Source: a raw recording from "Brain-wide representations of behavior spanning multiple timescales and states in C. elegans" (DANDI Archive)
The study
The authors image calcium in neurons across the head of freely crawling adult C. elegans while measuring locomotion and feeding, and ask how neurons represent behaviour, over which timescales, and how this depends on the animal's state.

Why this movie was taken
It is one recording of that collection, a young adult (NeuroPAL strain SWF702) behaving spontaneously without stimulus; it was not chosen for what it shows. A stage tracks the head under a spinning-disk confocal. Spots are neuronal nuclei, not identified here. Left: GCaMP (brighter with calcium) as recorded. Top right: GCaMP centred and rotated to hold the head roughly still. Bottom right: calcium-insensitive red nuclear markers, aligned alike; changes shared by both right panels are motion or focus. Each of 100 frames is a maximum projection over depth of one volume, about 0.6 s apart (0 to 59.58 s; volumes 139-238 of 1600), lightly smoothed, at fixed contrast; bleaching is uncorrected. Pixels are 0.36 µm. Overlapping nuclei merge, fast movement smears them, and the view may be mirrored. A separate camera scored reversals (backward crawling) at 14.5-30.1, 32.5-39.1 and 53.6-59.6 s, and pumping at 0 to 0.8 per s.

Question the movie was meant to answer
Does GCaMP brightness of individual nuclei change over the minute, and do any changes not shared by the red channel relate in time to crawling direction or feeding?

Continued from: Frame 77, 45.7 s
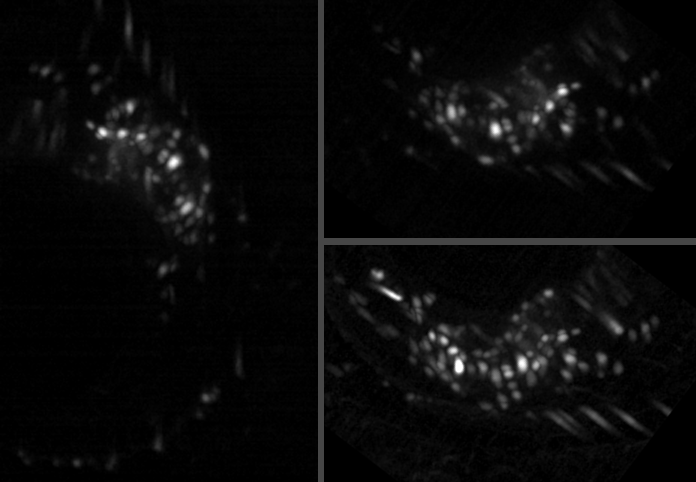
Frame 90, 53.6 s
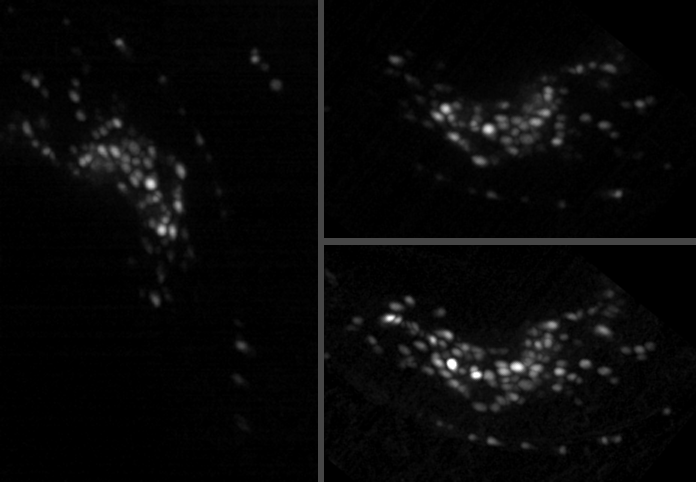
The worm unwinds its omega-like turn in stop-start pulls and reaches the onset of its third scored reversal. The head keeps almost the same heading for 8 s while the trunk slides past its convex side, streaking at 49.3, 50.6 and 52.4 s but sharp in between. By 53.6 s the neck bend is shallower and the body no longer curls ahead of the nose, so muscles on the concave side have probably partly relaxed.

The bright nucleus near the row's rear is now the rear cell. It stays bright from 46.9 to 52.4 s, then loses nearly half its GCaMP by 53.6 s as backward movement begins, with little change in its red marker. This repeats its fall in the first reversal. Just behind it, the tip cell fades steadily, by over a third relative to its red marker. The front cell and mid-row nucleus drift down too, so the neurons that rose during reversal are declining together. The edge cell is highest near 49–50 s and has partly fallen by 51.8 s, ahead of the scored reversal, so it is less tightly tied to direction. Recorded speed is near zero here, so the rear cell marks not reversing, or turning, rather than fast forward crawling.

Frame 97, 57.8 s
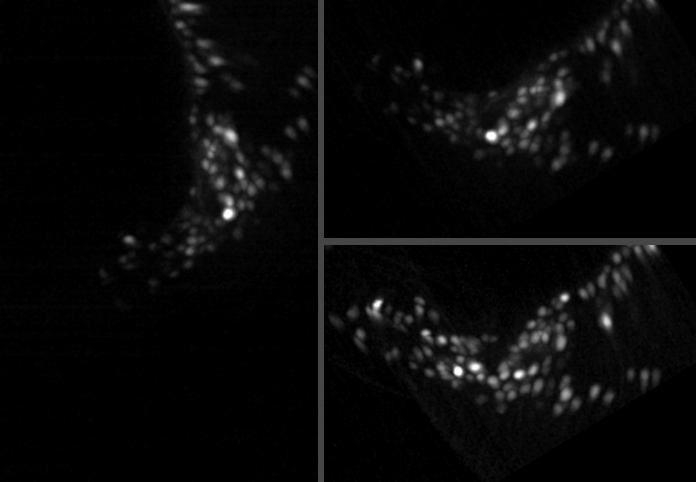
The worm backs out of its omega-like turn during the third scored reversal. The head rotates through more than 200°, mostly between 54.2 and 57.8 s, as the trunk whips round and blurs the posterior ganglia at 55.4 s. By 56.6 s the body file no longer lies alongside the head, and head and neck are nearly straight. The neck then bends again toward the tip cell's side by 57.8 s, so muscles there have probably relaxed and recontracted as a backward-travelling wave arrived.

The same exchange of activity follows as in the first reversal. The tip cell, lowest near 54.2 s, doubles its GCaMP by 57.2–57.8 s and gains well over half relative to its red marker; the front and mid-row cells recover too. The rear cell completes its fall within a second or two of onset and stays dim, and the edge cell declines toward its red marker's level. Two reversals with the same opposite changes make coincidence or a single posture unlikely.

A pair of nuclei ahead of the nerve ring, bright at 53.6 s, is much dimmer by 57.2–57.8 s although red markers nearby persist. Reversal-linked inactivation is plausible, but roll is not excluded.

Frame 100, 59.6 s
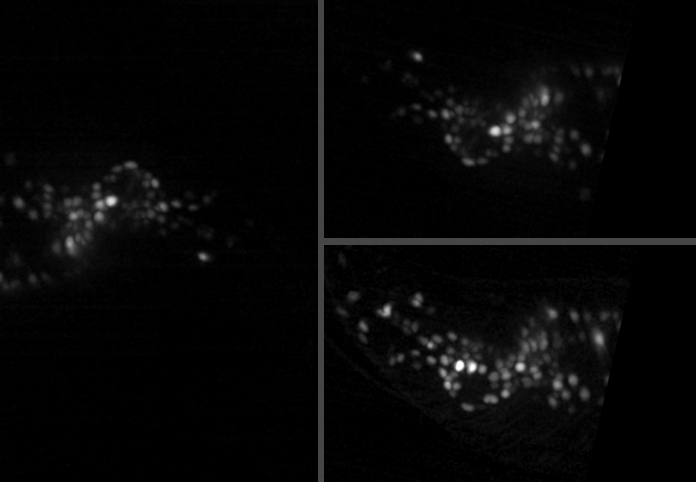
The worm keeps backing up while its head swings steadily through roughly 130° in 1.8 s. The head stays bent toward the tip cell's side, but the ganglia behind it shorten and the trunk lies less steeply to them. Muscle contraction is therefore probably being redistributed as the wave passes. On the convex side, nuclei separate into an arc around a nucleus-poor space in both channels, a tissue rearrangement or roll rather than new activity.

The tip cell looks weaker at 59.6 s, but its red marker weakens more, so its calcium is probably still climbing. The front cell remains brightest and also gains on its red marker. The rear cell stays dim and the edge cell ends level with its red marker. A nucleus near the nose stands out slightly more, though its red marker also becomes more distinct.

Over the minute, the rear cell's two falls, soon after 14.5 s and around 53.6 s, are the best evidence of a direction-linked change, with the edge cell a looser partner. The tip cell rises in both reversals and fades slowly between, consistent with a slowly clearing reversal signal. None of these cells follows the coarse pumping record.

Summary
The worm's head neurons exchange signals in the nerve ring and drive muscles that bend the body. Nuclear GCaMP reports their calcium with some delay. The worm crawled forward swinging its head, then backed up from 14.5 to 30.1 s as its neck bent alternately to each side. A deep bend formed as this run ended and persisted through a 2.4 s break. After the second reversal (32.5–39.1 s), the worm curled to the same side in a probable omega turn. It looped past its own body by 43.9 s, partly unwound, and backed out during the third reversal from 53.6 s.

Two sets of neurons changed in opposite directions. The rear and edge cells brightened by 5.4 and 7.2 s, fell after 14.5 s, returned from about 44–45 s and were low again by 57 s. The tip cell, a separate nucleus just behind the rear cell, faded until 15 s, rose through the first reversal, stayed high to about 43 s, faded to 54 s and rose again. The front and mid-row cells followed it more weakly.

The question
Yes for direction, within one minute of one worm. Relative to its red marker, the rear cell's GCaMP was about 4 before the first reversal and at 46–52 s, and about 1.4 by 55–60 s, falling around both reversal onsets it could be followed through. The edge cell was similar, but began falling before the third reversal. The tip cell went from 0.7 at 15 s to about 1.9 or more by 26 s, where the display clips it, then to 0.8 at 54 s and 1.6 at 59.6 s. Neither set switched in the 2.4 s break, and recovery after the second reversal took about 5 s, so these signals are slower than the scored switches. Feeding shows no clear link: the rear cell was high both when pumping was 0.8 per s (6–12 s) and when it was zero (48–53 s). Six-second pump averages could hide faster relations. Overlap and roll leave single values uncertain; traces from nuclei tracked in three dimensions are needed.

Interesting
1. Two opposing sets of neurons exchange activity. The tip cell's course resembles AVA, known to rise from reversal onset, peak near its end and decay slowly [PMC8439659]; the rear cell behaves like a forward-linked neuron. I am confident of the opposite changes, not of identity. In another worm of this collection, nuclei behind the nerve ring also brightened after a long reversal began and stayed bright. Test: identify both cells by NeuroPAL, average over all reversals in the 1600 volumes, then silence the tip cell and ask whether the rear cell stays high.

2. Both completed reversals ended in deep bends toward the tip cell's side, probably ventral. Omega turns are known to begin with a steep ventral head bend, and RIV and SMD are implicated [PMC3614513]. I am confident of the side, but two events could match by chance. Test: assign the ventral side anatomically, count turns over many reversals, and inhibit RIV or SMD.

3. The third reversal began while the worm was still partly curled, and it straightened while backing. Contact with its own body might trigger such backing, but this is a guess, since contact was not visible. Test: relate reversal onset to self-contact in behavioural video, and compare touch-defective *mec-4* mutants.

